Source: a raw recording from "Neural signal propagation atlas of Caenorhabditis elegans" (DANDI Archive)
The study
The authors activate single head neurons of immobilized, awake C. elegans with a cell-sized two-photon spot, usually about every 30 s, while imaging calcium across the head. They ask how activity passes between neurons and how this compares with the anatomical wiring.

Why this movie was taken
It is an excerpt from one of 113 wild-type-background recordings (up to 40 min each) made to build the atlas; it was not chosen for its content. Young adult, strain AML462, with nuclear GCaMP6s (brighter = more calcium) and the light-activated actuator GUR-3/PRDX-2 throughout the neurons. Left: fluorescence; small spots are neuronal nuclei. Right: change against the first 7 s (orange up, blue down, saturating at ±85%), each frame averaged with the one before; movement gives paired orange and blue edges. A ring marks the laser's aim from 3 s before a pulse, red during it. Pulses: SAAVR, 7.5-8.0 s; an unidentified neuron, 38.3-38.8 s. A flash only during a pulse may be artefact. Clip 0-58.99 s, 119 frames, 2 volumes/s. Each frame is a maximum projection of about 25 planes, so depth is lost and nuclei may overlap. No motion or bleaching correction; scale not recorded; the view may be rotated or mirrored.

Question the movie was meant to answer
Does calcium change in the targeted neuron or in any others around each pulse and, if so, where, when and in which direction?

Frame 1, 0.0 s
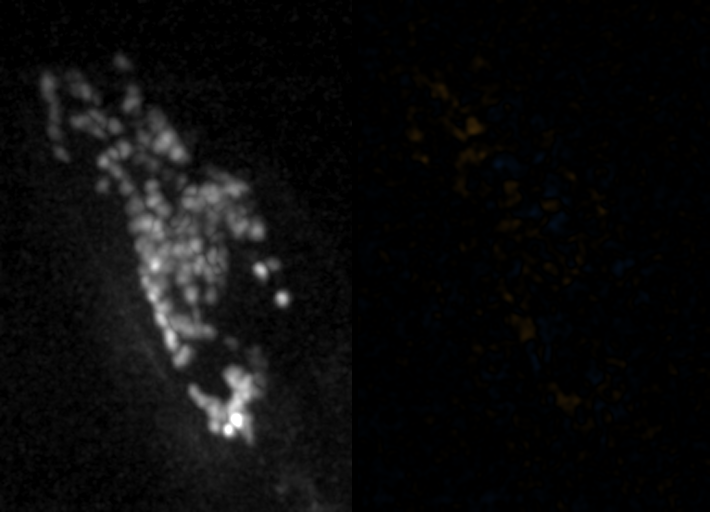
The head nervous system of an awake but immobilized worm is being filmed: well over a hundred neurons, whose cell bodies pack into ganglia around the nerve ring, the neuropil where most of their synapses lie. Only nuclei are labelled, so the ring and its processes are unseen. The sparser, tapering group is probably toward the nose, the dense middle probably the ganglia near the ring, and the separate bright cluster probably a more posterior ganglion.

Many worm neurons signal with graded voltage changes. Depolarization opens calcium channels, and nuclear GCaMP6s follows the resulting calcium with some lag. Signals pass on through chemical synapses, gap junctions and released neuropeptides. Here GUR-3 with PRDX-2 should let light depolarize one chosen cell, first SAAVR, an interneuron that other work links to head bending and reversals. The question is which partners then rise or fall.

For now the network is at unstimulated baseline. No aim ring is present, and the map against the first 7 s holds only faint, scattered patches of both signs, some paired as slight movement would make them. Nuclei differ in brightness, but expression and overlap in depth contribute, so the brightest need not be the most active.

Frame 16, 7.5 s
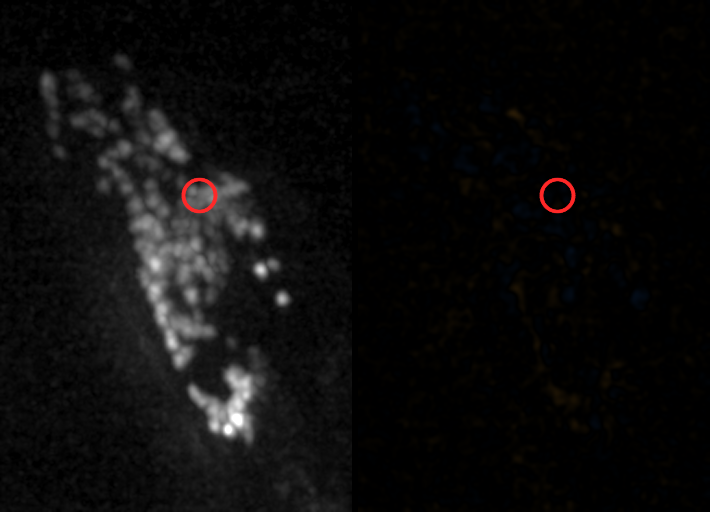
The head network stays near rest up to the pulse, and SAAVR, now under the laser, shows no calcium response yet. Its nucleus lies at the edge of the dense ganglion group that faces the sparser group toward the nose, and the aimed spot stays close to baseline. The faint rises and falls elsewhere are scattered, of both signs and no stronger than at the start, so slight tissue movement and noise explain them better than signalling. No neuron shows a large spontaneous transient, although slow drifts could hide because these seconds are themselves the reference.

A silent first half second does not mean the stimulus failed. GUR-3 is a gustatory-receptor-family protein that works with the peroxiredoxin PRDX-2, probably sensing light-generated peroxide. SAAVR must then depolarize, admit calcium and pass it to the nucleus before GCaMP6s brightens. Averaging with the preceding frame would further dilute an early rise.

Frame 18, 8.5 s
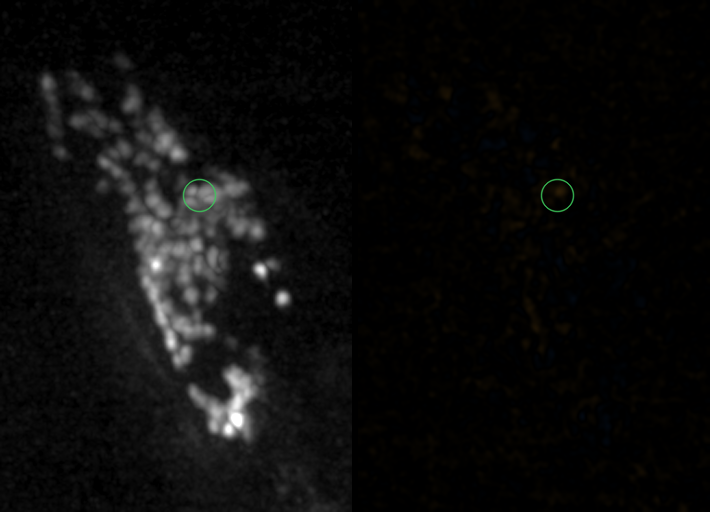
SAAVR is starting to respond. Its nucleus brightens by about a third in the volume that ends the pulse (8.0 s) and is still about 25% up at 8.5 s, with the laser off and no matching fall beside it. A laser flash would vanish with the light, so the part that remains is better explained by calcium entry, although the 8.0 s volume itself may contain some artefact. The rise looks faint in the map, which damps dim nuclei and averages in the preceding volume, yet it is about four times the scatter of SAAVR's own baseline. It has lasted only two volumes, so it needs to persist before it counts as a firm response.

Such a quick start means that GUR-3/PRDX-2 can depolarize the cell within about half a second of light, and peroxide that lingers afterwards would probably keep driving it. No other neuron shows a distinct change, so there is no sign yet that SAAVR's activity has reached its partners.

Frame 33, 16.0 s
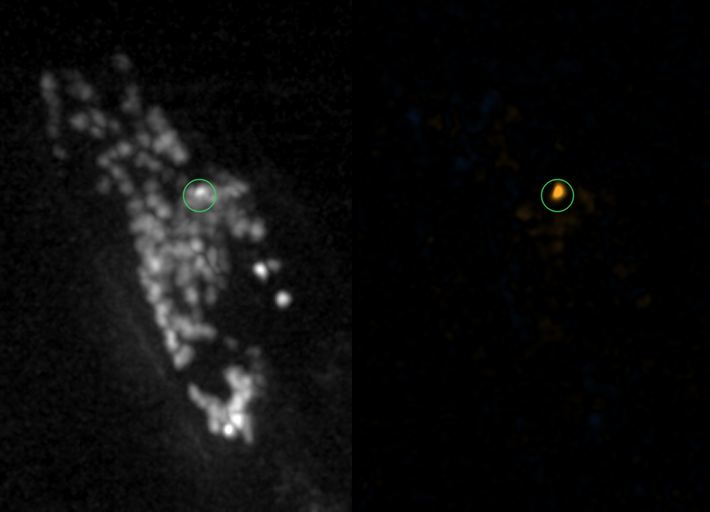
A neuron at the aimed position, most likely SAAVR, has now entered a strong calcium transient, in two steps. The small rise that began with the pulse weakened but did not vanish: from 9 to 11.5 s the nucleus stayed about 20% above rest, more than any other nucleus I can separate, so it was probably a real early response. Calcium then rose steeply from 12 s, doubled the nuclear signal by 13 s and is about 160% up now, at the map's limit. The nucleus itself brightens, with no matching fall beside it, which argues against movement, and the light is long off, which rules out a laser flash.

The steep phase lags light onset by over 4 s, more than GCaMP6s kinetics alone would explain. Perhaps lingering GUR-3 signalling slowly brought the cell to a threshold, or partners fed excitation back. A spontaneous event, or an overlapping neuron at another depth, remains possible for this second step. A few neighbours toward the dense ganglia show faint, inconsistent rises, too weak to call propagation.

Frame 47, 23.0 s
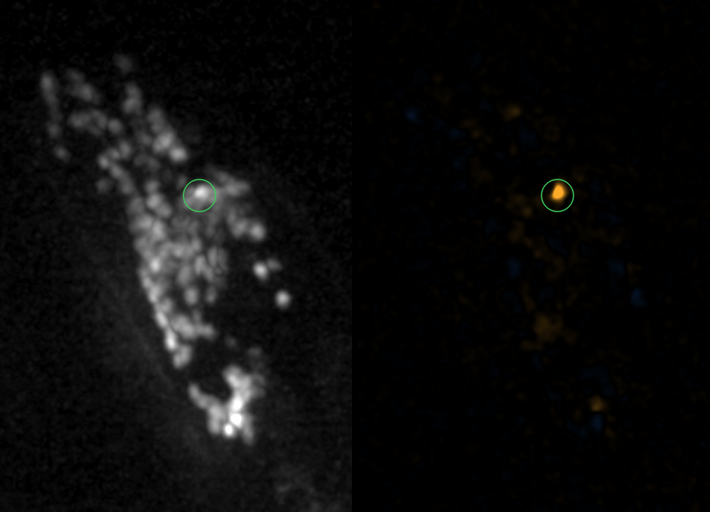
The neuron at the aimed position, most likely SAAVR, is holding its calcium high rather than recovering. Its nucleus stays near the map's +85% limit throughout, roughly ten seconds after the steep rise began. The nuclear signal may have dipped slightly around 22 s, but the saturated map hides modest changes.

GCaMP6s and nuclear calcium both decay slowly, yet so flat a signal suggests that calcium entry continues. Some worm neurons sustain plateau depolarizations through voltage-gated channels; SAAVR may be doing this, or GUR-3/PRDX-2 signalling or recurrent input may be keeping it depolarized. Persistence alone does not settle whether the light caused the rise.

Partners still show no comparable response. A weak rise recurs at the posterior end of the dense ganglia from 17 s, a possible candidate for propagation or slow drift. The small posterior-cluster rise has a fall beside it, so slight movement explains it better.

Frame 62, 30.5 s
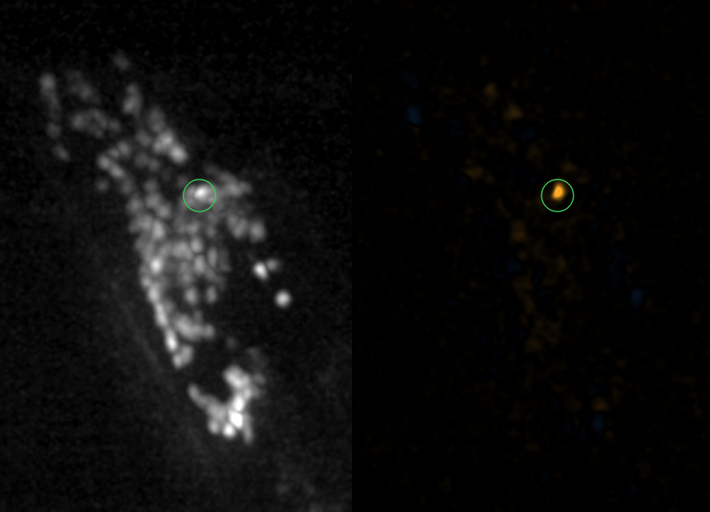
The neuron at the aimed position, most likely SAAVR, is still holding its calcium high, about 17 s after the steep rise and more than 20 s after the light. Its nucleus remains near the map's limit, although the strongly raised core is smaller than at 23 s. The nuclear rise has slipped from about 190% to about 160% above rest since 24.5 s, a small partial loss rather than a collapse. A single brief calcium entry should have cleared much further by now, even with slow GCaMP6s and nuclear buffering. So a sustained depolarization, intrinsic or driven by lingering GUR-3/PRDX-2 signalling, still seems the better guess.

The head network has not followed it. The weak rise I raised as a candidate at the posterior end of the dense ganglia has faded into scattered flicker, which weakens the case for propagation. Faint rises toward the nose are no steadier. Partners may receive only subthreshold or balanced input, or respond too weakly to see in this projection.

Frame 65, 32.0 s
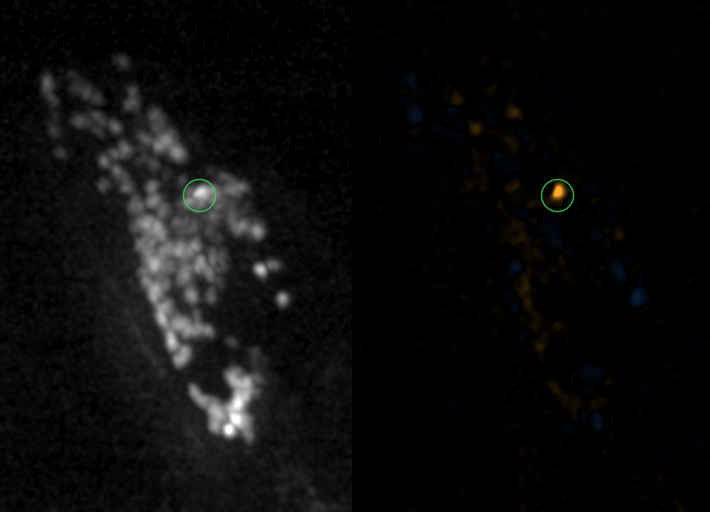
The neuron at the aimed position, most likely SAAVR, is still holding its calcium high, now about 24 s after its pulse. Its nucleus stays near the map's limit, and the small loss I noted at 30.5 s has not gone further. The nucleus looks slightly softer and dimmer in the last second, but other bright nuclei soften with it, so this probably isn't falling calcium.

Elsewhere, the isolated neurons beside the dense ganglia and part of the posterior cluster now show weak falls, while a weak band of rises runs along the opposite flank of the ganglia. Inhibition could lower calcium in partners, but opposite signs on opposite flanks, appearing together, fit a small shift or tilt of the head better. The most isolated neuron has a nucleus-sized decrease with no clear rise beside it. Yet it has flickered about 10-15% below its earliest brightness since before SAAVR's pulse, so slow drift or focus explains it better than inhibition evoked by SAAVR.

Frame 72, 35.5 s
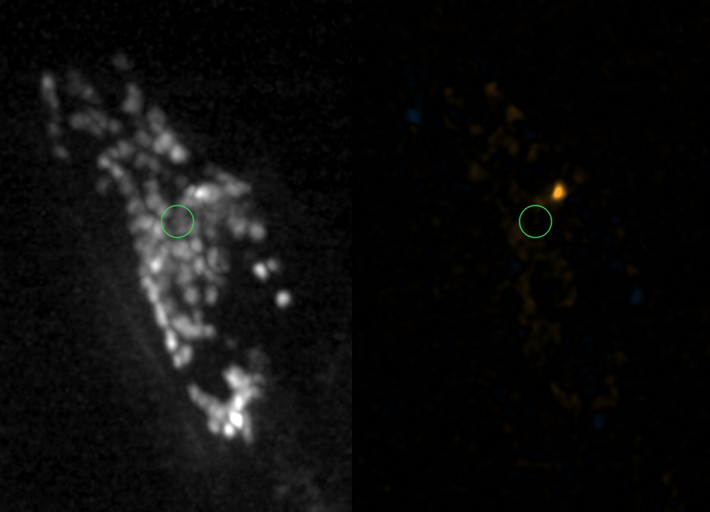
The network is about to receive its second stimulus while the neuron at SAAVR's aimed position is still strongly active. Its nuclear calcium has stayed near the map's limit, about 22 s after the steep rise, with no clear decline. The laser's aim has now moved to an unidentified neuron slightly deeper in the dense ganglia, but no light has been delivered. The new spot is dim and close to baseline, with only faint rises like those around it, so the target starts without an evident transient of its own. Any later response will have to be read against a network that may still be receiving SAAVR's output.

The opposing pattern across the ganglia has weakened, with the band of rises breaking into diffuse flicker, as expected from a small head shift rather than propagation. The isolated neuron's fall recurs but has become fainter and fluctuates, so I now doubt that it is sustained inhibition.

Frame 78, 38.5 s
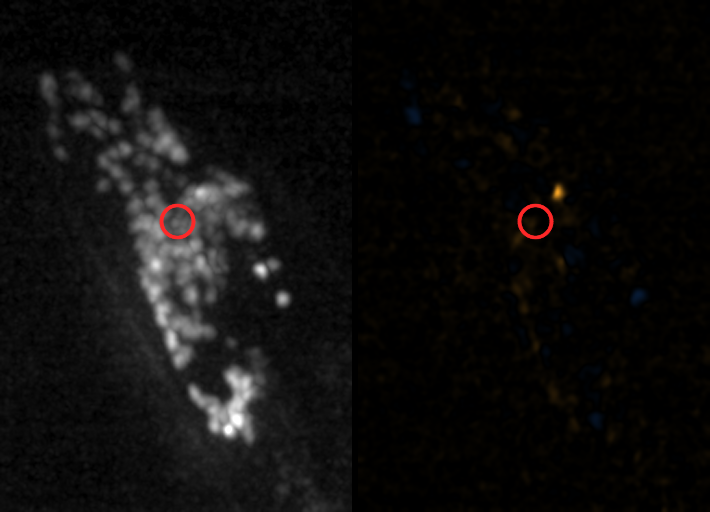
The second target is now under the laser but shows no calcium response. Its spot holds only a faint rise, little stronger than the flicker that was there before the light. The pulse began about 0.2 s ago, so GUR-3/PRDX-2 has hardly had time to depolarize the cell, and averaging with the preceding volume would dilute any early gain.

The neuron at SAAVR's aimed position stays strongly active, but its nucleus dropped by about a fifth at 38.0 s, just before the light, and its raised core is now smaller and less saturated than at 37.5 s. Its plateau may be starting to decay about 25 s after the steep rise, and this pulse cannot be the cause of a drop that preceded it. However, posterior nuclei dim in the same volumes and small falls appear beside the ganglia, so a slight shift in depth could also explain it.

The weak rise at the posterior end of the dense ganglia returned at 36-37.5 s and was fading before this pulse, so this stimulus did not cause it. The isolated neuron's fall also strengthened before the light, after nearly vanishing around 36.5-37 s; drift or movement remains likelier than inhibition.

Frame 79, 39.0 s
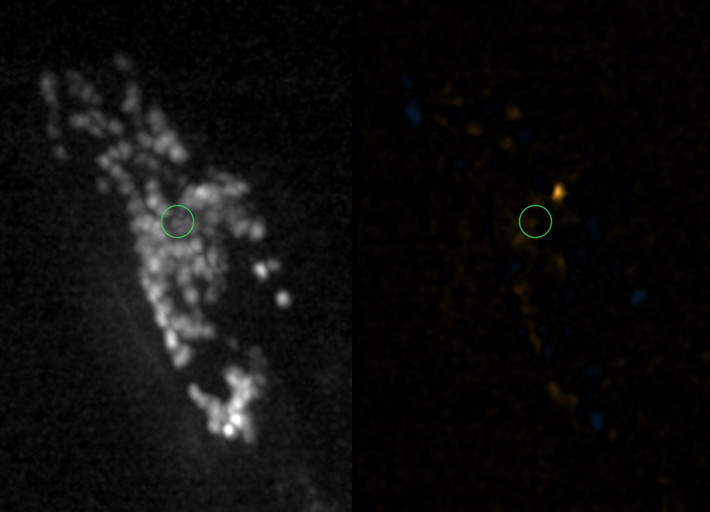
The second target still shows no calcium response, although its pulse has just ended. Its spot keeps the same faint, diffuse rise it had before the light. A slight brightening in the single volume during the pulse is already gone, and the dark background rose with it, so laser light rather than calcium probably explains it. This is only about 0.7 s after light onset, and the map still averages in the volume taken during the pulse, so a slow GUR-3/PRDX-2 response remains possible. SAAVR's position took several seconds to rise strongly, if that rise was evoked at all.

The neuron at SAAVR's aimed position remains strongly active. Its raised core is about as large and intense as at 38.5 s, so the possible decay I raised there has not progressed. It is most likely still depolarized, and the new pulse has not visibly altered it.

No other neuron changes distinctly. The isolated neuron's fall persists but began before this pulse, and the weak rises in the ganglia and posterior cluster still lie near falls, as slight movement would produce.

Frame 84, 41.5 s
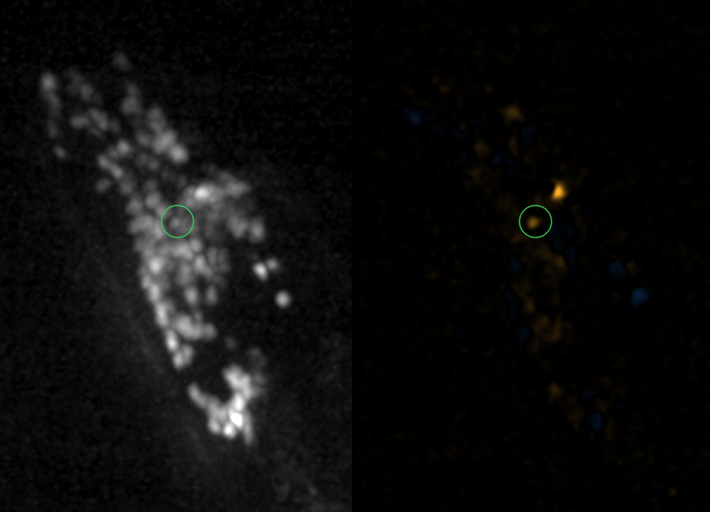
The second target is now responding, about 2.7 s after its light pulse began. Its spot stayed near baseline through 40.5 s. By 41.0 s a compact, nucleus-sized rise appeared, and it is stronger in the map at 41.5 s. The nucleus itself brightens in the fluorescence and has no matching fall beside it, so calcium entry explains it better than movement, and the laser has been off too long for a flash.

The delay exceeds GCaMP6s lag alone, as did the steep phase at SAAVR's position, though it is shorter here and no clear small rise came first. Two delayed rises, each at the aimed cell after its own pulse, strengthen the case that both were light-evoked. Probably GUR-3/PRDX-2 signalling depolarizes these cells slowly, until voltage-gated calcium channels open. Coincidence or input from other neurons remains possible.

The neuron at SAAVR's position rebounds at 41.5 s, but since 38.0 s its rise has averaged about a quarter below its plateau. Posterior nuclei that dimmed with it have recovered, so a depth shift alone no longer explains the loss, and its plateau is probably starting to run down. No other neuron joins in clearly; the isolated neuron's fall still fluctuates.

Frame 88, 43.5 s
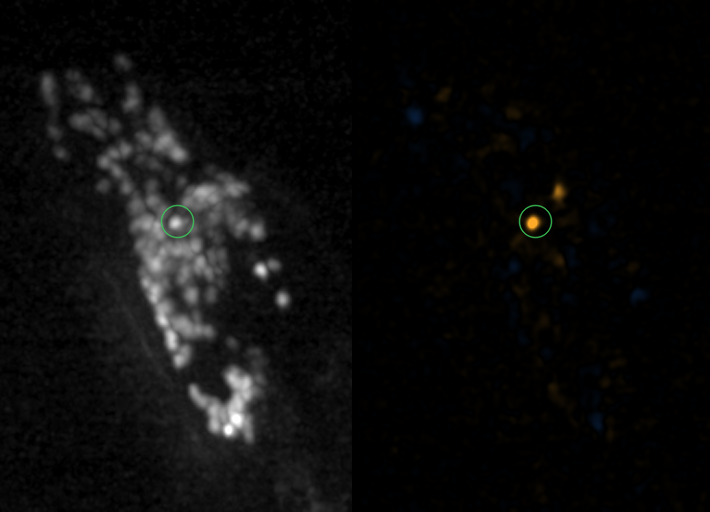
The second target has gone from a modest response to a strong calcium transient. Its nucleus gained little until 42.0 s, then brightened through 42.5 and 43.0 s to the map's limit by 43.5 s, with no matching fall beside it. The steepening about 4-5 s after the pulse fits slow GUR-3/PRDX-2 depolarization that probably recruits voltage-gated calcium channels.

Over the same seconds, the neuron at SAAVR's position goes on losing calcium. Its rise has dropped from about 165% at 37.5 s to below 100% now, its core in the map is clearly below saturation, and the nucleus itself dims. Other nuclei nearby do not fade in step, so defocus of the whole head is unlikely, though a local depth shift could contribute. Because the loss began about when the second pulse arrived and well before the second target rose, that neuron's activity is unlikely to have started it. After roughly 30 s the plateau is probably ending by itself, as its sustaining currents inactivate; inhibition from the second target could at most be adding to the decline.

No other neuron joins in; the weak rises through the ganglia fade.

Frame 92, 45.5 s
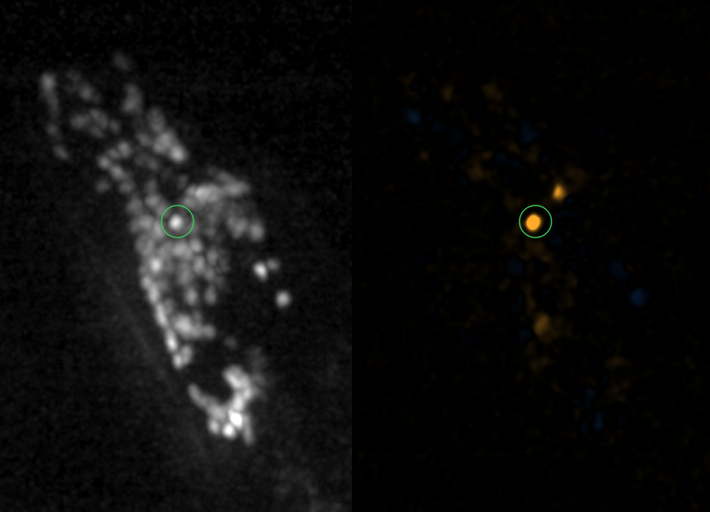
The second target is still loading calcium about 7 s after its light pulse. Its nucleus brightens further, to about four times its resting signal by 45.0 s, and its saturated core in the map widens, then levels off at 45.5 s. With the laser long off, this fits a depolarization that now sustains itself, probably through voltage-gated calcium channels with lingering GUR-3/PRDX-2 drive.

The neuron at SAAVR's position pauses in its decline. Its rise stays below the earlier plateau, but is slightly stronger at 45.5 s than at 43.5 s while the second target is more active, which also speaks against simple inhibition. A partial plateau decay or a small depth shift would fit.

A single nucleus at the posterior end of the dense ganglia now rises, compact by 45.0 s and about 50% above rest over the last second, while the nuclei packed around it hardly change. It could be downstream of the second target, which became strongly active just before. Earlier rises there were more diffuse and averaged only about 15%, so this one stands out, although spontaneous activity is still possible. The isolated neuron's weak fall continues.

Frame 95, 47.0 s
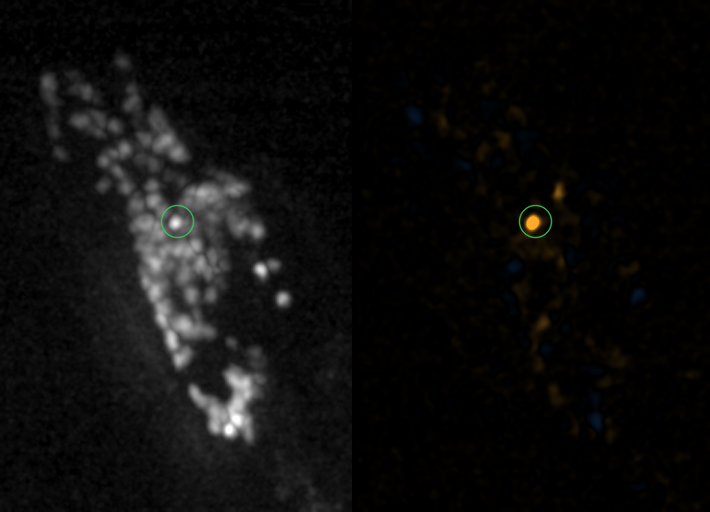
The two stimulated neurons are now diverging: the second target holds its calcium high while the neuron at SAAVR's position resumes its decline. The second target's nucleus stays at the map's limit about 8.5 s after its light pulse, with its saturated core hardly changed, so it has probably entered a plateau like the one at SAAVR's position, sustained by continuing calcium entry.

SAAVR's rise was steady until 46.0 s, then weakened through 46.5 and 47.0 s to a thinner, dimmer patch, so the pause I noted at 45.5 s was brief. Its plateau is probably running down. Nuclei along the flank of the ganglia also soften from 46.5 s, so a small depth shift may exaggerate the loss.

The posterior ganglion neuron peaked around 46.0 s and has weakened during that same softening, but it is still about 35% above rest, more than double its level before this transient. Its rise has therefore lasted 2 s so far, which keeps it a candidate partner of the second target without proving propagation. The isolated neuron's weak fall persists.

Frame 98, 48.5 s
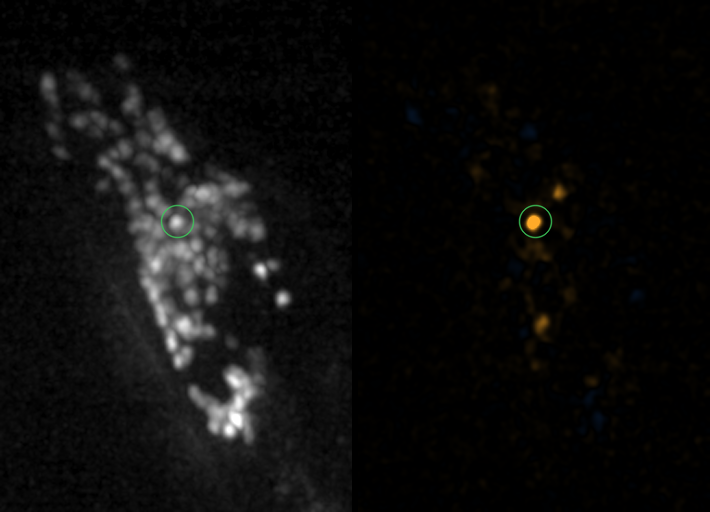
The second target is still holding its calcium high about 10 s after its light pulse. Its core in the map stays saturated at nearly the same size, so continuing calcium entry through a plateau depolarization remains the best guess. The nucleus looks dimmer at 47.5 and 48.5 s but brightens between them at 48.0 s, so this is not yet a decay.

The neuron at SAAVR's position has stopped losing calcium for the moment. Its rise is a little fuller at 48.0-48.5 s, though far below its old plateau. Nuclei along the flank of the ganglia sharpen at the same time, so part of the drop I read at 47.0 s was probably a depth shift.

The posterior ganglion neuron strengthens again, to about 75% above rest at 48.5 s, its highest level so far. The nuclei touching it stay almost unchanged, so sharper focus can explain little of this gain and rising calcium explains it better. It follows the second target's activation by several seconds and could be a downstream partner, but spontaneous activity is not excluded and propagation stays unproven. The isolated neuron's fall has nearly gone, arguing against sustained inhibition.

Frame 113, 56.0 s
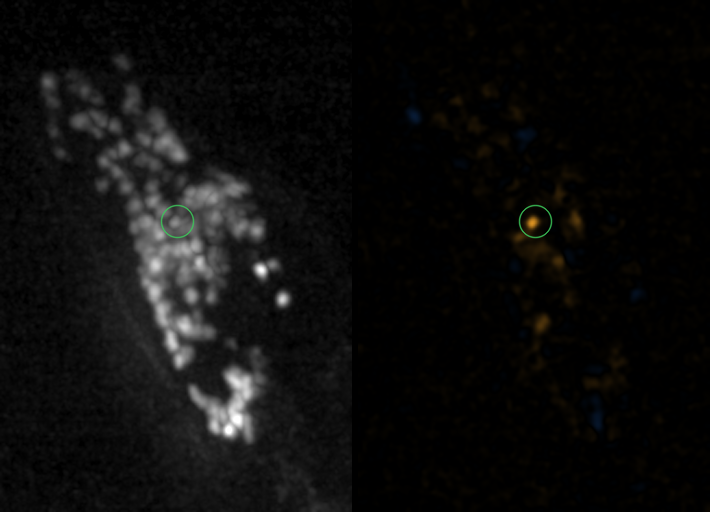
The second target is now recovering. Its saturated core shrinks gradually from about 50 s, and by 56.0 s the rise is below the map's limit and its nucleus barely stands out from its neighbours. The isolated nuclei stay crisp, so falling calcium explains this better than defocus of the whole head. Calcium entry has probably slowed as GUR-3/PRDX-2 drive fades or channels inactivate, letting pumps and buffers clear the nucleus. Strong elevation lasted only about 12 s, against nearly 30 s at SAAVR's position, so the plateau I proposed at 47.0 s was short-lived.

The neuron at SAAVR's position also fades, but slowly, and keeps about a quarter more signal than at rest at 56.0 s.

The posterior ganglion neuron stays about 55% up from 48.5 to 55.0 s before weakening, its steadiest spell. This is clearly larger than anything it did before the second pulse, so it is the best candidate partner of the second target, though one trial cannot exclude spontaneous activity. A neuron on the ganglion's flank rises faintly from about 52 s and is some 60% up by 56.0 s; this could be late propagation or slight movement. The isolated neuron's weak fall has returned and still fluctuates.

